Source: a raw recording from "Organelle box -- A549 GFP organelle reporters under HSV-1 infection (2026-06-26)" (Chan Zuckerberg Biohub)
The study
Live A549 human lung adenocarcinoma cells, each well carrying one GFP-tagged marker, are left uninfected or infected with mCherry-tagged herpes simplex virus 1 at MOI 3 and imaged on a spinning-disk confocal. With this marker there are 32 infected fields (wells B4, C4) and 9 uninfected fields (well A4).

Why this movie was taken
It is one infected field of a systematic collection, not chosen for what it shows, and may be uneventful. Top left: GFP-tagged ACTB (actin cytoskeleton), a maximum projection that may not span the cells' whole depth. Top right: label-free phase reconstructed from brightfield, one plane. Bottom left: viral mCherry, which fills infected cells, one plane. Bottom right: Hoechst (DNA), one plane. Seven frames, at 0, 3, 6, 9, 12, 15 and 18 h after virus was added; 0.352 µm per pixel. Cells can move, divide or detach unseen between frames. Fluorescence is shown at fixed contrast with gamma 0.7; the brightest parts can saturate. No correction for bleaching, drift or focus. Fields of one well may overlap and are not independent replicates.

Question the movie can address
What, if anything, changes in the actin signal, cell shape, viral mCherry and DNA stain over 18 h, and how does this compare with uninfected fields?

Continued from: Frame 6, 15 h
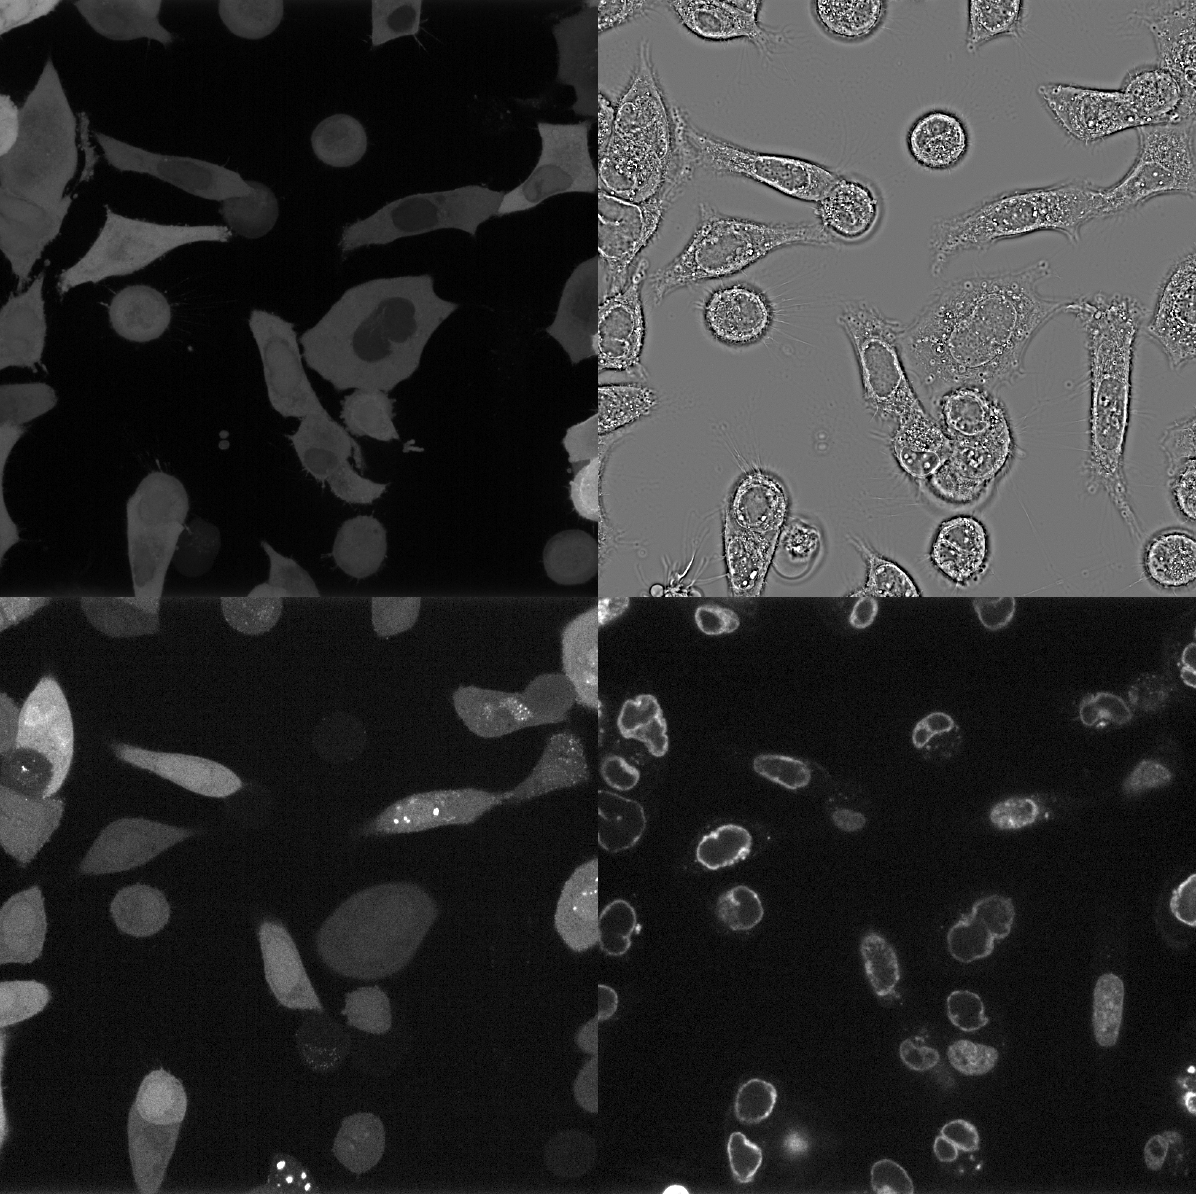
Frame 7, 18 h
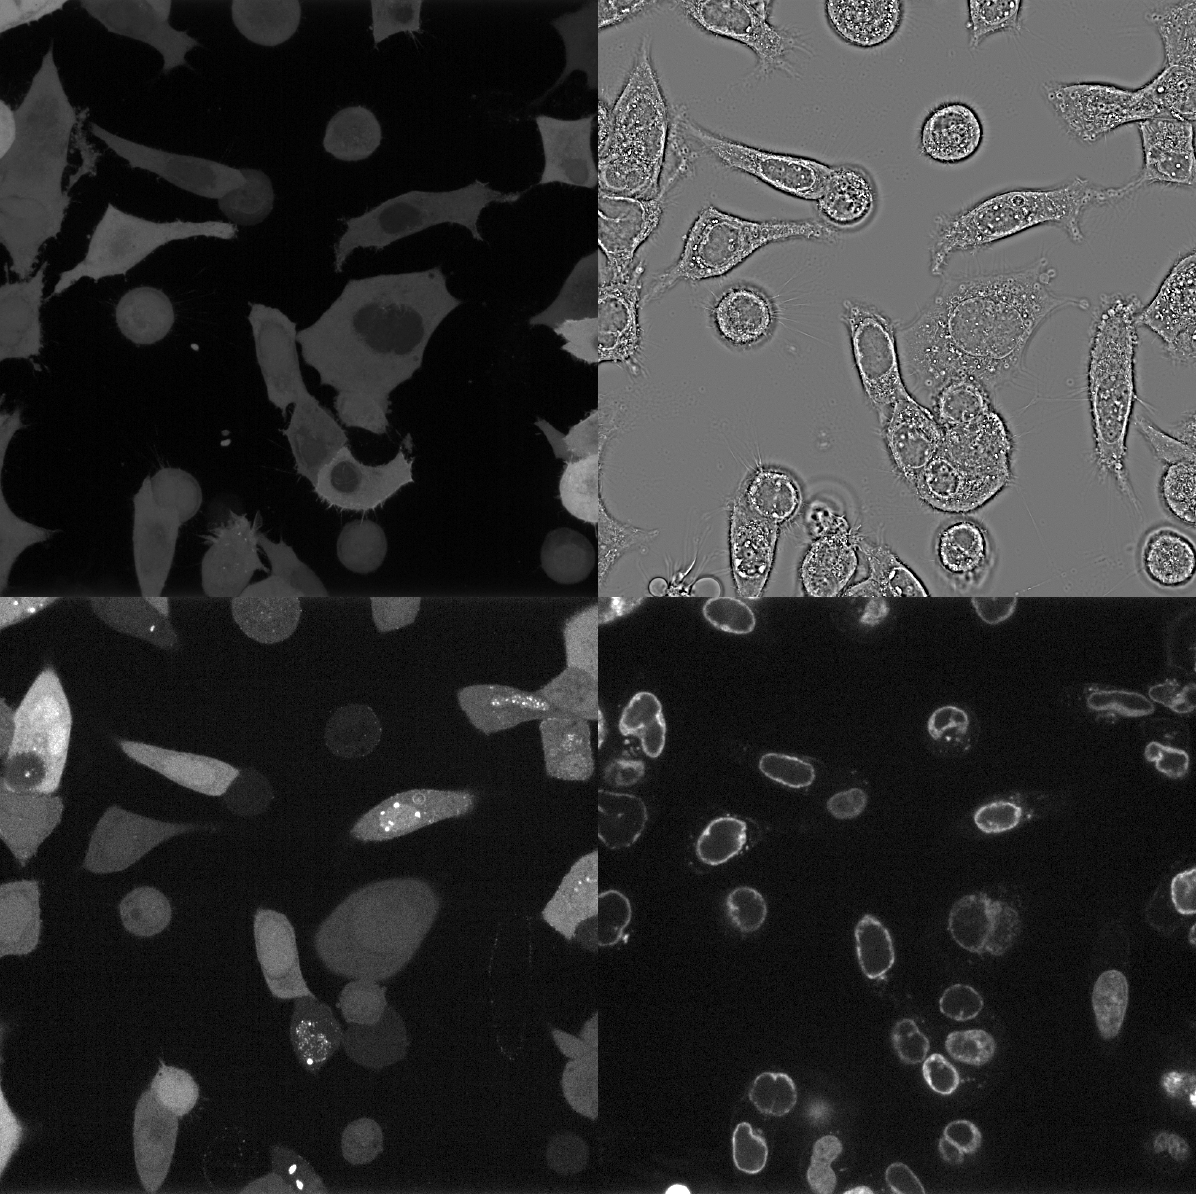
Infection reaches its most advanced stage here, and viral protein is again regrouping. The original puncta cell has larger foci inside its nucleus and a small ring of mCherry around a vacuole-like body just outside it. Its Hoechst, rimmed at 6 h but mottled from 9 to 15 h, is again a clean rim, so the optical plane may affect how cleared this nucleus looks. In the central cluster, a cell with only faint specks gains many bright granules over its nucleus.

Two late cells turn clearly mCherry-positive: the once-blebbing round cell and a cluster cell without GFP-ACTB. The latter's nucleus is still filled, so lack of the tag did not protect it and reporter can precede chromatin clearing. Fine mCherry dots trace the outlines of the mCherry-negative spindle and a spiky cell newly in view at the bottom; both have filled nuclei and dark interiors. These could be progeny virions from neighbours bound at the surface, if the tag is on a virion protein, or shed debris. The isolated round cell has similar rim dots, but it is itself positive.

Actin still supports spreading: a cluster cell has opened into a spiky crescent around its GFP-dark neighbour, despite a rimmed nucleus and no detectable mCherry. Most rounded cells stay round, and GFP-ACTB shows no shared filament change. By contrast, uninfected fields are now nearly confluent, still dividing and free of rimmed, cleared nuclei like these, so both the lasting loss of spread area and the nuclear remodelling probably belong to infection, the nuclear change more uniformly than rounding.

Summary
A549 cells spread by balancing actin-driven protrusion and adhesion against cortical tension, while HSV-1 converts the nucleus into a virus factory. At 0 h the cells formed a flat, sub-confluent sheet with mostly filled nuclei and no detectable mCherry. By 3 h some had contracted or blebbed, and by 6 h the sheet had broken into rounded and spindle-shaped cells, many with retraction fibres. Faint mCherry appeared at 6 h, then spread and brightened from 9 to 18 h. Hoechst shifted from texture to thin rims around cleared interiors, probably as replication compartments displaced host chromatin. Shape remained dynamic: some infected cells re-spread at 9–12 h and one rounded again at 15 h, so actin and adhesion still worked. Viral puncta, nuclear in the best-followed cell, and granules regrouped through 18 h. Uninfected fields did the opposite: cells stayed flat, divided and filled the gaps.

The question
Largely yes. GFP-positive cells covered 68% of this field at 0 h, 31% at 6 h and 30% at 18 h; two other infected fields also lost cover by 6 h and recovered little. Three uninfected fields rose from 44–57% to 81–92%. Nuclei brighter at the rim than the centre went from none at 0 h to about half at 9 h and two thirds at 18 h here, against 0–8% in uninfected fields throughout. mCherry was absent at 0–3 h, faint at 6 h and widespread from 9 h, and stayed at background in uninfected fields. Nuclei in the three uninfected fields rose by about 40%, while the count in the three infected fields did not grow, so expansion stopped. Rounding began before detectable mCherry and did not track its level.

GFP-ACTB stayed mostly diffuse with no shared filament change. Its level around nuclei fell 33–46% in infected fields, but also 25–38% in uninfected ones, so most dimming need not come from infection. Limits are three fields per condition, one control well that may not have been mock-treated, 3 h gaps, single optical planes and uncertain cell identities.

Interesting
1. Contraction precedes the reporter by hours and partly reverses. In fibroblasts the viral shutoff nuclease lowers integrin-adhesion gene expression by 8 h (PMC7925104), while the viral pUL7–pUL51 complex stabilises focal adhesions (PMC5215335); early loss and later re-spreading could reflect such opposing actions, which is a guess. High confidence in the timing, low in the mechanism. Test: live paxillin and traction imaging every 10 minutes with mock-treated and UV-inactivated-virus controls.

2. Several cells lack visible GFP-ACTB, including two flat cells with filled nuclei at 6 h. Both later contracted, and one became mCherry-positive by 18 h; another GFP-dark cell was positive by 6 h. GFP darkness therefore does not mean resistance, though these two were late. Low confidence in any link. Test: score mCherry onset against GFP level across all fields, including untagged A549.

3. mCherry dots outline negative cells at 18 h. They could be bound progeny virions that have not yet produced detectable infection, or debris. Moderate confidence in location, low in identity. Test: stain non-permeabilised cells for viral glycoprotein and block attachment with heparin.

4. Chromatin change and reporter are uncoupled in single cells: the crescent cell has a rimmed nucleus without detectable mCherry, while a GFP-dark cluster cell has mCherry with a filled nucleus. Because rims are nearly absent from uninfected fields, they probably mark infection, but neither readout alone catches every cell. Moderate confidence. Test: image faster with ICP4 and ICP8 staining and a viral polymerase inhibitor.

